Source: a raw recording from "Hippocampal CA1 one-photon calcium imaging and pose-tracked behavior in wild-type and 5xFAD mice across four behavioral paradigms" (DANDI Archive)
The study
201 sessions from 47 mice in three open-field paradigms and a contextual fear task, collected to ask how CA1 cells represent place, movement, objects and context across days, genotypes and treatments.

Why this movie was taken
It is one routine recording, not chosen for its content. Mouse F07, a 5xFAD (Alzheimer's model) male aged 11 months, moves freely on its first 5-min exposure to a fear-conditioning chamber, a week before any shock or injection. Dorsal CA1 is filmed through a GRIN lens; GCaMP6s brightens as neuronal calcium rises. Left: fluorescence, fixed contrast. Right: local dF/F above each pixel's 30th percentile, diffuse background removed, black 0 to white +12.6%; field-wide changes show only on the left. Pixels are 2.5 µm. The clip lasts 59.43 s (178 frames, about 0.33 s each, 10 raw frames averaged), starting 239 s into the session; fast events are blurred. Rigid motion correction was applied; bleaching was not corrected. Behaviour is not visible. The authors scored freezing at 30.6-32.6, 34.0-37.3, 37.8-39.1 and 41.6-44.3 s; the body motion index (2-s means) is highest at 20-22 s (613) and ranges from 29 to 400 otherwise.

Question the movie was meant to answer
Which spots in the CA1 field change in brightness, when, and does any change coincide with movement or freezing?

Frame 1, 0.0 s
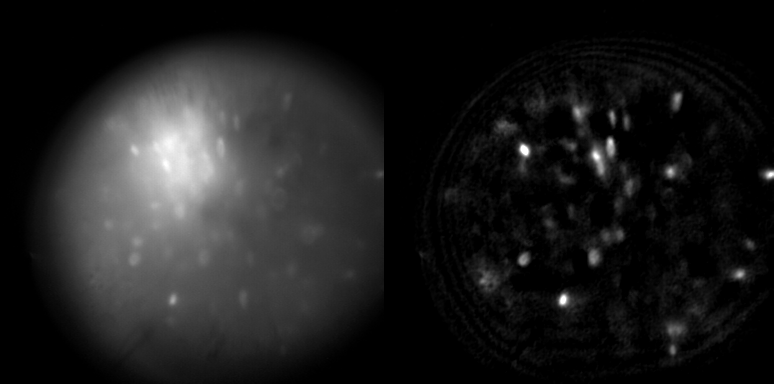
Pyramidal neurons of dorsal CA1 are the likely source of most compact spots here. They receive input from CA3 and entorhinal cortex, and in other recordings only a small fraction fire at once, often in bursts tied to the animal's location. Spikes open voltage-gated calcium channels, and GCaMP6s reports the calcium rise with a decay of around a second or longer, so each spot reflects recent firing rather than single spikes. The experiment asks which cells become active as this 5xFAD mouse moves through or freezes in a chamber not yet paired with shock.

At the start, activity is sparse: a handful of cells stand strongly above their own baselines, including three widely separated ones, while perhaps a dozen others are moderately raised. Their scatter fits CA1's lack of strict spatial mapping. Some have elongated profiles near the hazy patch, possibly somata with proximal dendrites or overlapping cells. The patch itself is bright in raw fluorescence but mostly dark in dF/F, so it probably reflects dense or out-of-focus indicator rather than local firing.

The authors scored no freezing at this moment. These cells may have fired before the clip began, and uncorrected bleaching could inflate early values, so their decay will be informative.

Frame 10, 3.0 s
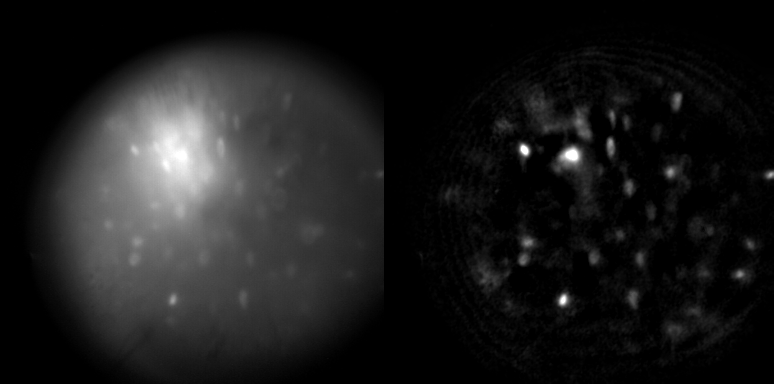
A source inside the hazy patch brightens twice, probably as one or a few neurons burst. It appears at 1.3 s, is already compact and bright by 1.7 s, sags by 2.4 s and climbs to a stronger peak at 3.0 s. The second peak is broader and centred several micrometres away, so one cell firing again and two overlapping cells are both possible. Raw fluorescence brightens at the same place, and a fainter extension beside it could be dendrites, neuropil or out-of-focus cells. So the patch is not merely inactive indicator, as the first note suggested: it contains active sources.

Meanwhile the elongated source beside the patch loses most of its signal within about a second and is gone by 3.0 s, as expected when firing stops and calcium is cleared. Of the three strongest cells at the start, the upper-left and lower ones barely fade, probably through continued firing or slow clearance, while the one at the field's edge loses about 40% of its signal. Two cells in the lower centre and one at lower left rise modestly.

No freezing was scored here, so these staggered changes occur without it.

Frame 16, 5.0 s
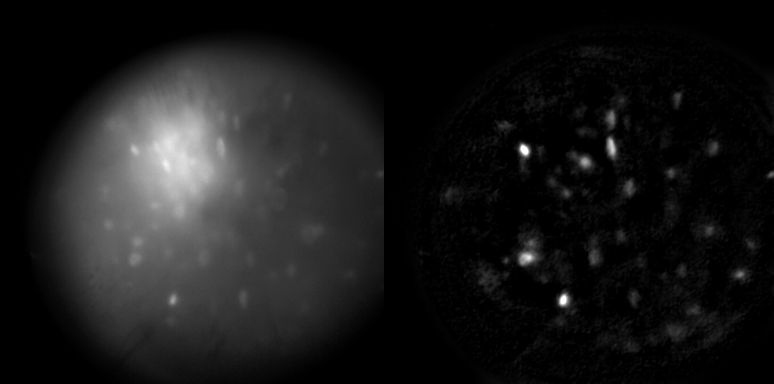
Activity inside the hazy patch passes from one source to a neighbour. The source that peaked at 3.0 s stays bright to about 3.7 s, is at half its strength by 4.4 s and is weak by 5.0 s as calcium clears. A second source, about 35 µm away, emerges at 4.0 s, dominates at 4.4 s and is fading by 5.0 s. Other cells hold their positions, so this is not tissue movement. Two neurons bursting in turn is the likeliest reading, though overlapping cells and dendrites cannot be separated here.

At lower left, the upper of two adjacent cells dims by 4.0 s, then the lower one brightens abruptly at 4.4 s and stays raised, probably after a fresh burst. The two lower-centre cells that had risen modestly now fade. Of the three strongest starting cells, two persist while the one at the field's edge falls to about a third of its starting signal, which argues against a uniform bleaching artefact.

No freezing was scored, so this turnover occurs without it.

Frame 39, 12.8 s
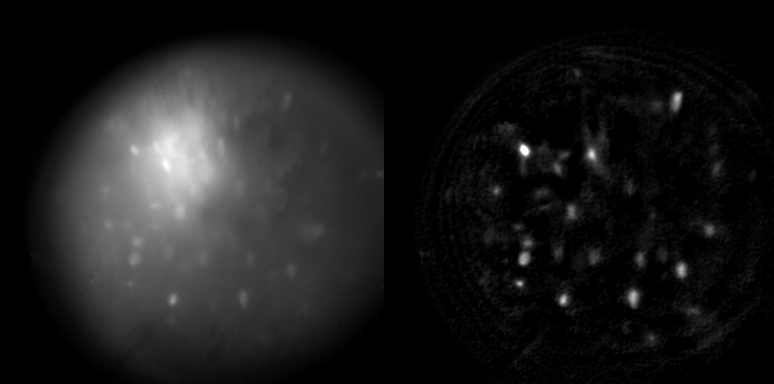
A previously quiet neuron at the lower left fires what is probably an intense burst. Absent at 5.0 s, it begins at 6.0 s and is the strongest source by 6.4 s, with a halo that is probably scattered light and a faint thin process that could be a dendrite. The signal shrinks through 8.7 s, is weak by 10.1 s and is nearly gone by 11.4 s. This fast rise and slower fall fits calcium entry during spiking, followed by clearance and GCaMP6s unbinding.

Its bright neighbour stays strong until about 10 s, then dims, leaving only the upper-left cell of the three starting cells near its original brightness. The elongated cells beside the patch fade too, while a lower-centre cell and one near the upper edge gradually strengthen, so the active set is turning over rather than bleaching uniformly.

Inside the patch, the source that lit at 4.4 s brightens again at 5.7 s, and it and a neighbour peak together near 7.1 s, perhaps through shared input. Another compact source with faint extensions appears by 12.8 s. None of this coincides with scored freezing or the 20-22 s movement peak.

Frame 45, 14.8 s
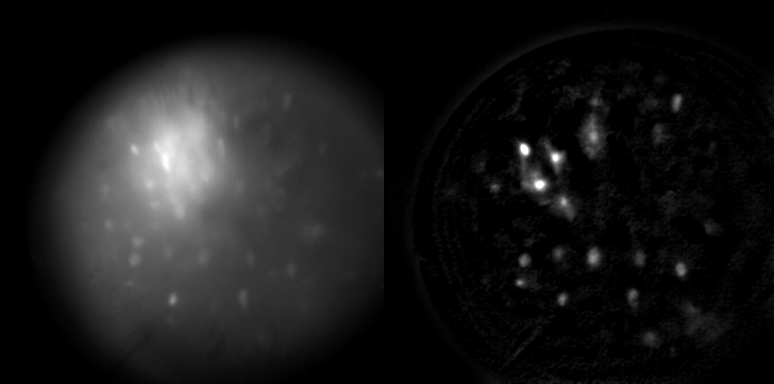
Several sources within and along the hazy patch light up one after another within about a second, either a run of bursts in neighbouring neurons or partly tissue moving into view. The compact source seen at 12.8 s peaks at 13.1 s and has halved by 13.8 s, and a broader, diffuse signal emerges just above it and peaks near 14.4 s, perhaps from an out-of-focus cell or neuropil. An elongated source at the patch's lower edge strengthens at 14.1 s, one inside the patch turns sharply bright at 14.4 s, and another appears abruptly beside it at 14.8 s. Their elongated flanks could be proximal dendrites or overlapping cells.

The field border jumps by about 5 µm at 14.1 s, and fluorescence across the whole field falls about 11% between 13.4 and 14.8 s. Brain motion or refocusing could therefore contribute, although the staggered onsets and the unchanged upper-left cell favour at least some real firing.

Below the patch, one cell strengthens until about 13.8 s, while several lower cells dim together. Calcium clearance could explain this, but the field-wide drop makes it uncertain. None of this overlaps scored freezing or the 20-22 s movement peak.

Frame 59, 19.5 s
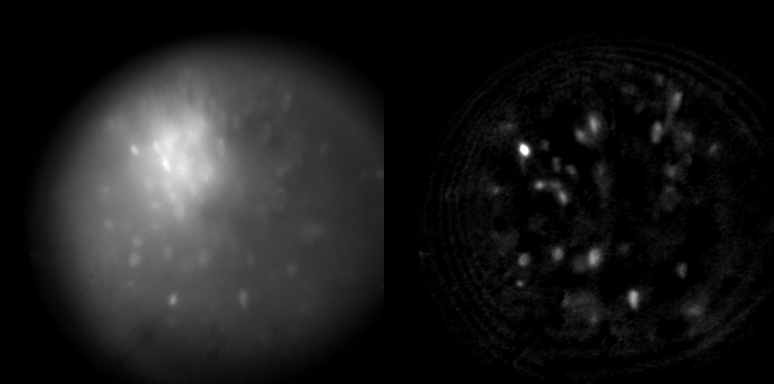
The run of activity in the patch dies down while fluorescence across the whole field sinks and then recovers. The field-wide signal reaches its low near 17-18 s, about 18% below 13.4 s, and is back up by 19.5 s. The border stays displaced until 17.5 s and returns by 18.1 s. Because the upper-left cell keeps the same contrast throughout, fading illumination or loss of focus everywhere is unlikely. Less neuropil or out-of-focus signal, blood flow or local tissue movement are candidates.

Of the two sources that turned sharply bright at 14.4-14.8 s, one drops to a plateau and loses the rest after the border returns; the other fades more slowly, perhaps because it keeps firing. Their neighbour at the patch's lower edge brightens abruptly at 17.8 s and is fading by 18.8 s. This suits a burst followed by calcium clearance, though it begins as the tissue moves back. The diffuse signal fades at the same moment, and two compact elongated profiles appear there by 18.8 s.

Below the patch, most cells dim until about 17 s, then two lower-centre cells and upper-right sources strengthen as the field recovers, so some of this may be shared optics rather than firing. All of it precedes the 20-22 s movement peak, without scored freezing.

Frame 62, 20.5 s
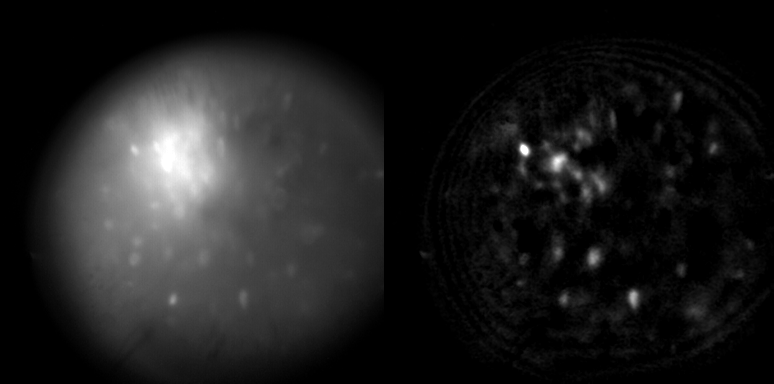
Sources within the hazy patch become active in quick succession as the 20-22 s movement peak begins. An elongated source in the patch and a diffuse one at its right flank strengthen by 19.8 s. The flank source sharpens at 20.1 s, and a source at the patch's core, rising from 20.1 s, becomes the patch's strongest by 20.5 s. Raw fluorescence rises across the whole field, outside the patch as well as in it, and by 20.5 s is about 25% above its 17.5 s low. Neuropil, out-of-focus cells, blood flow or brain motion could all add to this diffuse signal.

In other recordings, locomotion often raises CA1 firing, but one overlap cannot establish that link here, and both the field-wide recovery (from about 18 s) and the first local rises precede 20 s. The upper-left cell and two lower-centre cells stay bright.

Meanwhile one upper-right source and a diffuse lower area lose most of their signal within about a second, fast for GCaMP6s, which keeps refocusing in play, while another upper-right source weakens only slightly. The curved group at the patch's lower edge also fades, and the lower cell that was strong at the start begins to recover.

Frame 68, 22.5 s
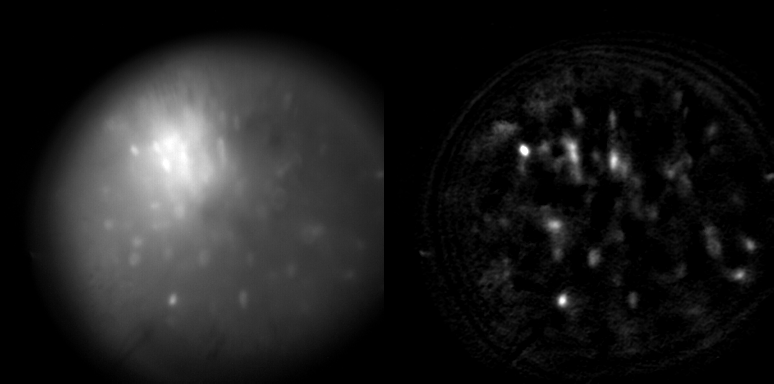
The field-wide signal peaks during the strongest movement even as the patch's local activity dies away. Raw fluorescence across the whole field reaches its highest level of the movie so far at about 21.2 s, roughly 10% above 19.5-20.1 s, and remains high at 22.2 s. Neuropil or out-of-focus activity recruited by movement would fit, but so would blood flow or brain motion. The upper-left cell's unchanged contrast argues against a change in illumination.

The core source, by contrast, is bright until 20.8 s and largely fades by 21.8 s, and a compact source at the patch's lower flank, clear at 20.8 s, declines by 21.5 s. Individual neurons therefore do not simply follow movement.

Below the patch, the lower cell that was strong at the start climbs back steadily and stays bright, and two cells near the right edge strengthen in parallel from about 20 s, while a lower-centre neighbour fades. These opposite trends argue against uniform brightening.

As the peak ends, an elongated source in the patch strengthens from 22.2 s, and another beside the patch and one below it brighten abruptly by 22.5 s. These are probably fresh bursts, although near-simultaneous changes leave brain motion possible. No freezing was scored.

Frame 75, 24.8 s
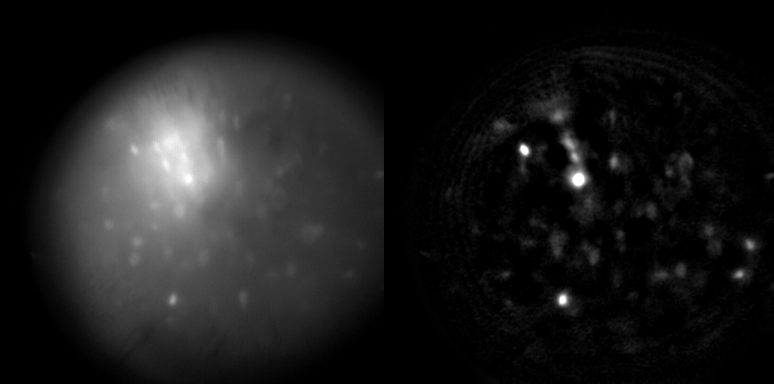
A neuron at the lower flank of the patch fires what is probably an intense burst about 2.5 s after the movement peak ends, with no freezing scored. Its compact, round profile is absent at 24.2 s, small at 24.5 s and the strongest source by 24.8 s. Raw fluorescence brightens at the same spot while most other cells hold steady, so local calcium entry explains this better than refocusing. A diffuse signal at the patch's upper edge appears at the same time, perhaps from out-of-focus cells.

The elongated source in the patch peaks at 22.8 s with a curved extension, then declines through 24.2 s as calcium clears; the curve could be a dendrite or overlapping cells. The sources that brightened beside and below the patch at 22.5 s are largely gone by 24.2 s. Over the same seconds raw fluorescence falls about 9% across the whole field, ending the rise that accompanied the movement peak, so a shared optical or diffuse change may contribute to their loss.

The upper-left cell and the lower one that climbed during the movement peak stay bright, probably through continued firing.

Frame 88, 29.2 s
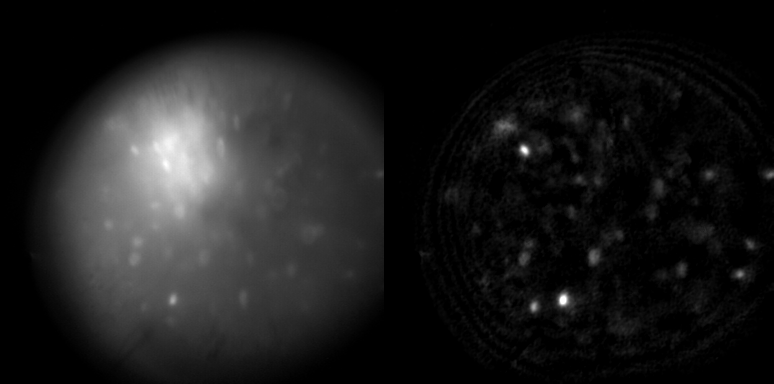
Brief bursts run out in separate neurons, two of which have fired before, and the patch becomes quieter 1.4 s before the first scored freezing. The lower-flank neuron shrinks through 26.9 s and is nearly gone by 29.2 s, a gradual decline that fits calcium clearance. The beaded extension above it fades too, perhaps a dendrite, although overlapping cells could look the same.

The cell just beside the patch that flared at 22.5 s brightens again by 25.5 s, peaks near 26 s and loses most of its signal by 27.9 s. A long, thin profile above it rises and falls with it. It could be a dendrite, but it also covers the place of an elongated cell active at the start. A source next to the flank neuron appears at 27.2 s and is weak by 29.2 s.

At lower left, the neuron that burst at 6.4 s fires again at the same spot: nearly silent at 27.2 s, it peaks near 28.2 s and is fading by 29.2 s. The lower cell beside it stays bright, while the long-bright upper-left cell loses about a quarter of its raw contrast between 24 and 28 s.

From about 28 s fluorescence rises again across the whole field, overlapping the second-highest movement (28-30 s).

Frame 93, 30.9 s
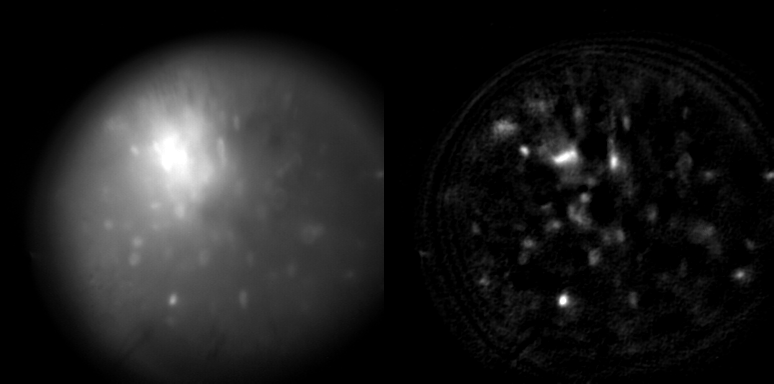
Activity returns to the hazy patch and strengthens sharply as the first scored freezing begins at 30.6 s. Weak sources inside it emerge from 29.5 s and are more widespread by 30.2 s, so the build-up starts about a second before freezing. Between 30.6 and 30.9 s, an elongated source in the patch and the flank cell that fired near 26 s brighten abruptly, and a curved group strengthens at the lower edge. Bursts in several neurons are likely.

Raw fluorescence behaves differently: it rises across the whole field, not only the patch, and tops out at 30.6 s, about 13% above 27.9 s. That slow rise overlaps the strong movement of 28-30 s and turns down as freezing starts, so it may belong to the movement just ended. Neuropil, out-of-focus cells, blood flow or a postural shift could produce it. Similar patch surges occurred without freezing, so this overlap does not establish a link.

The lower neuron stays bright while its neighbour fades by 30.2 s, as expected for calcium clearance. The long-bright upper-left cell dims further. Its contrast is falling in raw fluorescence too, so background removal is not the cause; slowing of its firing or local loss of focus could be.

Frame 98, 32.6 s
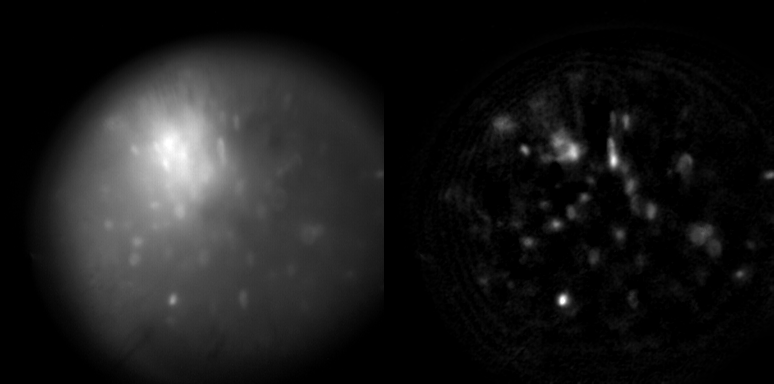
Activity in and beside the hazy patch changes hands during the first scored freezing bout rather than staying uniformly raised. The elongated source in the patch peaks at 31.2 s, then declines as calcium clears, leaving a broader, dimmer signal centred slightly above it by 32.6 s, probably a neighbouring or out-of-focus cell. A compact neuron at the patch's lower edge brightens abruptly to a peak at 31.2 s and is weak by 32.6 s, as expected after a brief burst.

The flank source dips by 31.9 s and recovers by 32.6 s, and its thin extension becomes clearer. That extension may be a dendrite, but it brightens while the flank cell dips and runs through the place of the elongated cell active at the start, so two overlapping cells fit at least as well. From 31.9 s a beaded chain emerges below it, perhaps several cells or a process. A rounded profile and a diffuse pair farther right also strengthen.

Raw fluorescence falls about 8% across the whole field between 30.9 and 32.6 s while the mouse freezes, mostly within the first second. Freezing therefore begins as the diffuse signal drops and as separate cells both rise and fall. Refocusing remains possible, although the lower neuron stays bright throughout.

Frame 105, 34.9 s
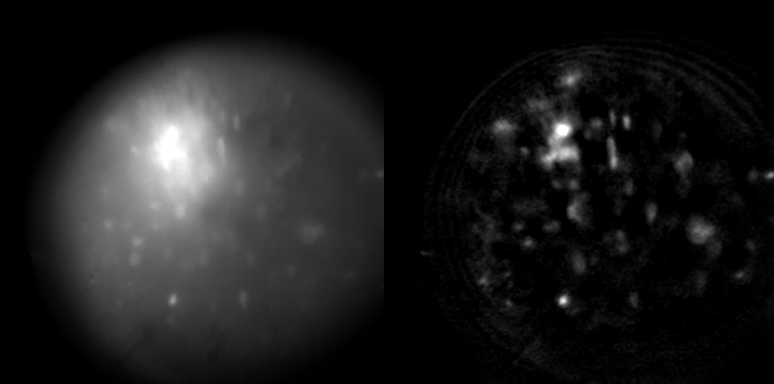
Sources in and around the hazy patch surge again at the start of the second scored freezing bout (34.0 s), after fading between bouts. The patch signal weakens through 33.2 s and is still low at 33.6 s. The flank source leads, rising at 33.6 s and peaking at 33.9 s, about when freezing starts; a source at the patch's upper edge follows within a frame, and by 34.2 s a broad signal fills the core. Several neurons probably burst together. Raw fluorescence rises about 5% in the patch, more than elsewhere, so this is chiefly local, with out-of-focus cells or neuropil likely adding.

A compact, round source then strengthens just above the core and is the brightest by 34.9 s, while the upper-edge and flank sources decline. This local rise fits a fresh burst in one neuron better than refocusing does. The near-simultaneous changes at 33.9-34.2 s are less secure, because the beaded chain also fades and motion could do both.

The lower neuron dims modestly but persists. Two patch surges have now begun near freezing onset, yet similar ones at 14.8 and 20.5 s did not, and the field-wide signal fell after the first onset but not the second, so the pairing remains suggestive only.

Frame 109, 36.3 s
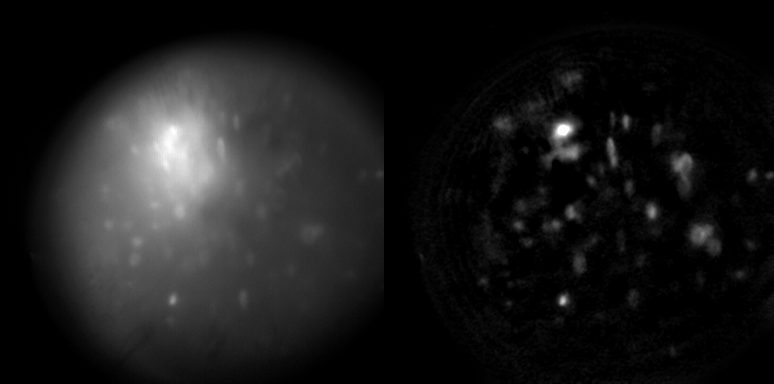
While the mouse keeps freezing, the patch's broad surge dies down but one neuron stays strongly active. The compact source just above the core broadens and stays bright from 35.3 to 35.9 s, and remains the strongest source at 36.3 s, longer than the brief bursts seen in several neighbours. Continued firing is likely, although slow GCaMP6s unbinding contributes. The core below it dims steadily, as expected when calcium clears. Raw fluorescence falls about 7% across the whole field, so diffuse or out-of-focus signal is fading as well.

Outside the patch, a neuron to its lower right brightens at 35.3 s, peaks near 35.6 s and is weaker by 36.3 s, consistent with a short burst. The rounded profile farther right gains a clearer tail, perhaps a dendrite or overlapping cell. Slight shifts of the field border leave refocusing possible for that change. The lower neuron persists but is weakening. Freezing therefore accompanies rises, persistence and decline in different cells, not a uniform response.

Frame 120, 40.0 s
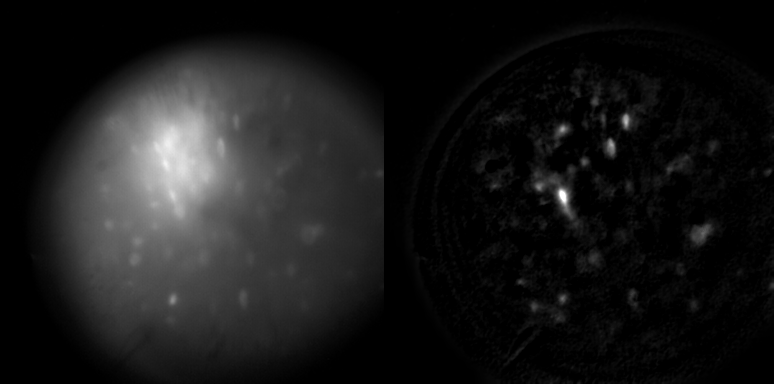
A neuron at the patch's lower edge fires what is probably an intense burst at 40.0 s, about a second after the third freezing bout (37.8-39.1 s) ends. It is absent at 39.6 s and near full strength one frame (0.3 s) later, and its tapering tail could be a proximal dendrite. A smaller, tailless event occurred at the same place at 17.8 s, so this is probably the same cell firing again. Raw fluorescence brightens along the same streak. The field border is displaced by about 5 µm from 39.6 s, so refocusing may add to this signal, but other sources brighten far less.

Before that, the neuron above the core dims gradually over more than 3 s, as expected if firing slows and calcium clears. The lower neuron also fades gradually, from 36 s onward, which suits slowing activity better than a sudden focus change. A source at the patch's left flank emerges at 36.9 s, peaks at 37.6 s, just before the third bout, and weakens only slowly during it. The short-burst cell to the lower right is gone by 38.3 s and the rounded profile farther right fades. The flank cell of the earlier surges stays quiet, while the elongated cell about 50 µm above it strengthens until about 39.3 s. Again, freezing accompanies opposite changes in different cells.

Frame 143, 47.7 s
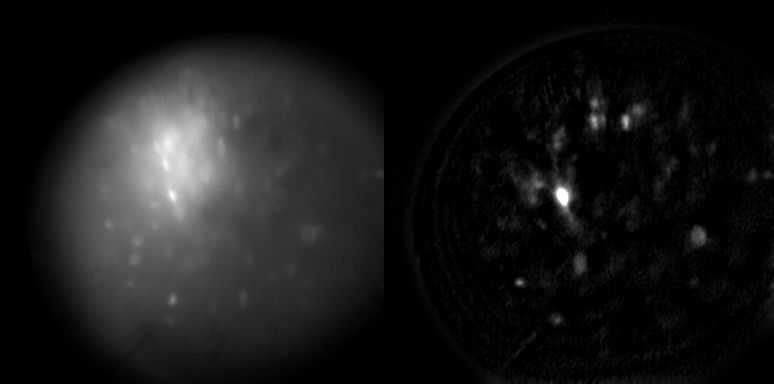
The neuron at the patch's lower edge bursts, recovers and then probably bursts again. Its calcium signal is still strong at 41.3 s, declines through the fourth freezing bout (41.6-44.3 s), is nearly gone by 46.3 s and jumps back by 47.3 s, becoming the strongest source over 3 s after freezing ends. The same tapering tail reappears with it, supporting a proximal dendrite. It also outlasted the border shift that began just before 40.0 s, so refocusing is unlikely to be the main cause of that rise.

As this neuron fades during freezing, a compact source in the core flares at 42.3 s and one at the upper edge at 42.6 s, probably from bursts in other neurons. The core source then declines gradually. The upper-edge source rebounds at 44.7 s and, after fading by 46.3 s, again at 47.3 s, so it probably bursts three times.

The lower-left neuron that burst at 6.4 and 28.2 s flares a third time at 41.3 s, just before freezing, and is weak by 42.6 s. A cell below the patch rises slowly until 46.3 s. The elongated cell above the flank fades away, while a separate cell about 70 µm farther up and the far-right source persist. Freezing again accompanies opposite changes in different cells.

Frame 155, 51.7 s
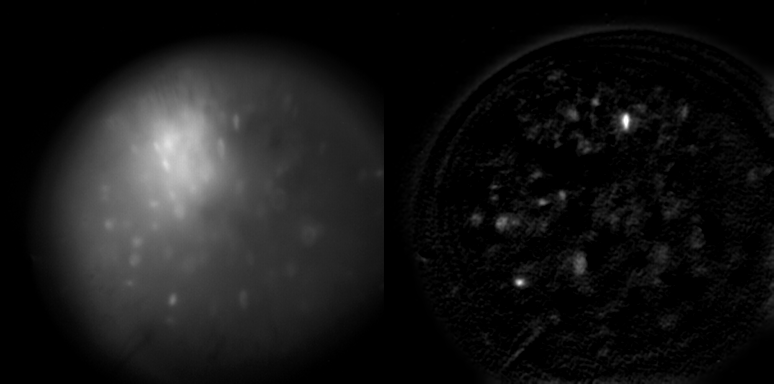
The neuron at the patch's lower edge falls silent or nearly so, and bursts pass to other cells. Its signal declines steadily over about 4 s to a faint spot at 51.7 s, as expected from calcium clearance and slow GCaMP6s unbinding. Its tail disappears by 49.7 s, well before the cell body. Thin dendrites can clear calcium faster, although a dimmer structure also drops out of view sooner.

A neuron to the left of the patch, quiet at 48.3 s, probably fires an intense burst by 49.0 s. Its curved halo, perhaps dendrites, neuropil or scattered light, is gone by 49.7 s, while the compact source fades more slowly. A neighbour rises from about 49 s and outlasts it. A source in the upper patch peaks near 49.4 s and then declines.

The cell above the right flank, which has been strengthening since about 44 s, is the brightest by 51.7 s, probably through repeated firing, while the rounded far-right source fades. Border movement at 51.7 s makes only the faintest late changes doubtful. This turnover occurs without scored freezing.

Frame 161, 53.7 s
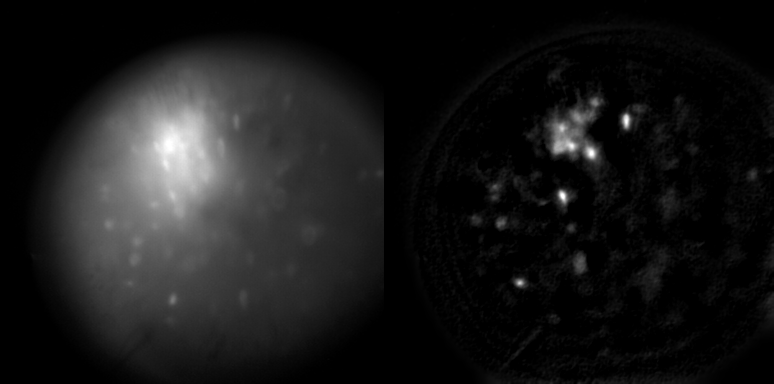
The neuron at the patch's lower edge fires again, probably its third burst since 40 s, after a smaller event at the same place at 17.8 s. It was nearly silent at 51.7 s, begins to brighten by 52.7 s, jumps at 53.1 s and peaks at 53.4 s. Only a short, faint tail returns with this weaker burst and it shrinks by 53.7 s while the cell body stays bright, compatible with a proximal dendrite.

A compact source at the core's lower right appears abruptly at 52.4 s, dims by 53.1 s and recovers by 53.7 s, perhaps two bursts from one cell. It lies where a compact source fired at 13.1 s, so it is probably that cell reactivated. The core then surges from 53.4 s as a broad, lumpy signal containing small bright points. Raw fluorescence brightens there more than elsewhere, so several neurons probably fire together, with added out-of-focus light or neuropil.

The cell above the right flank stays bright, slightly weaker by 53.7 s, while the cells left of the patch fade, which argues against uniform refocusing. This surge comes over 9 s after the last scored freezing, further weakening any specific link to freezing onset.

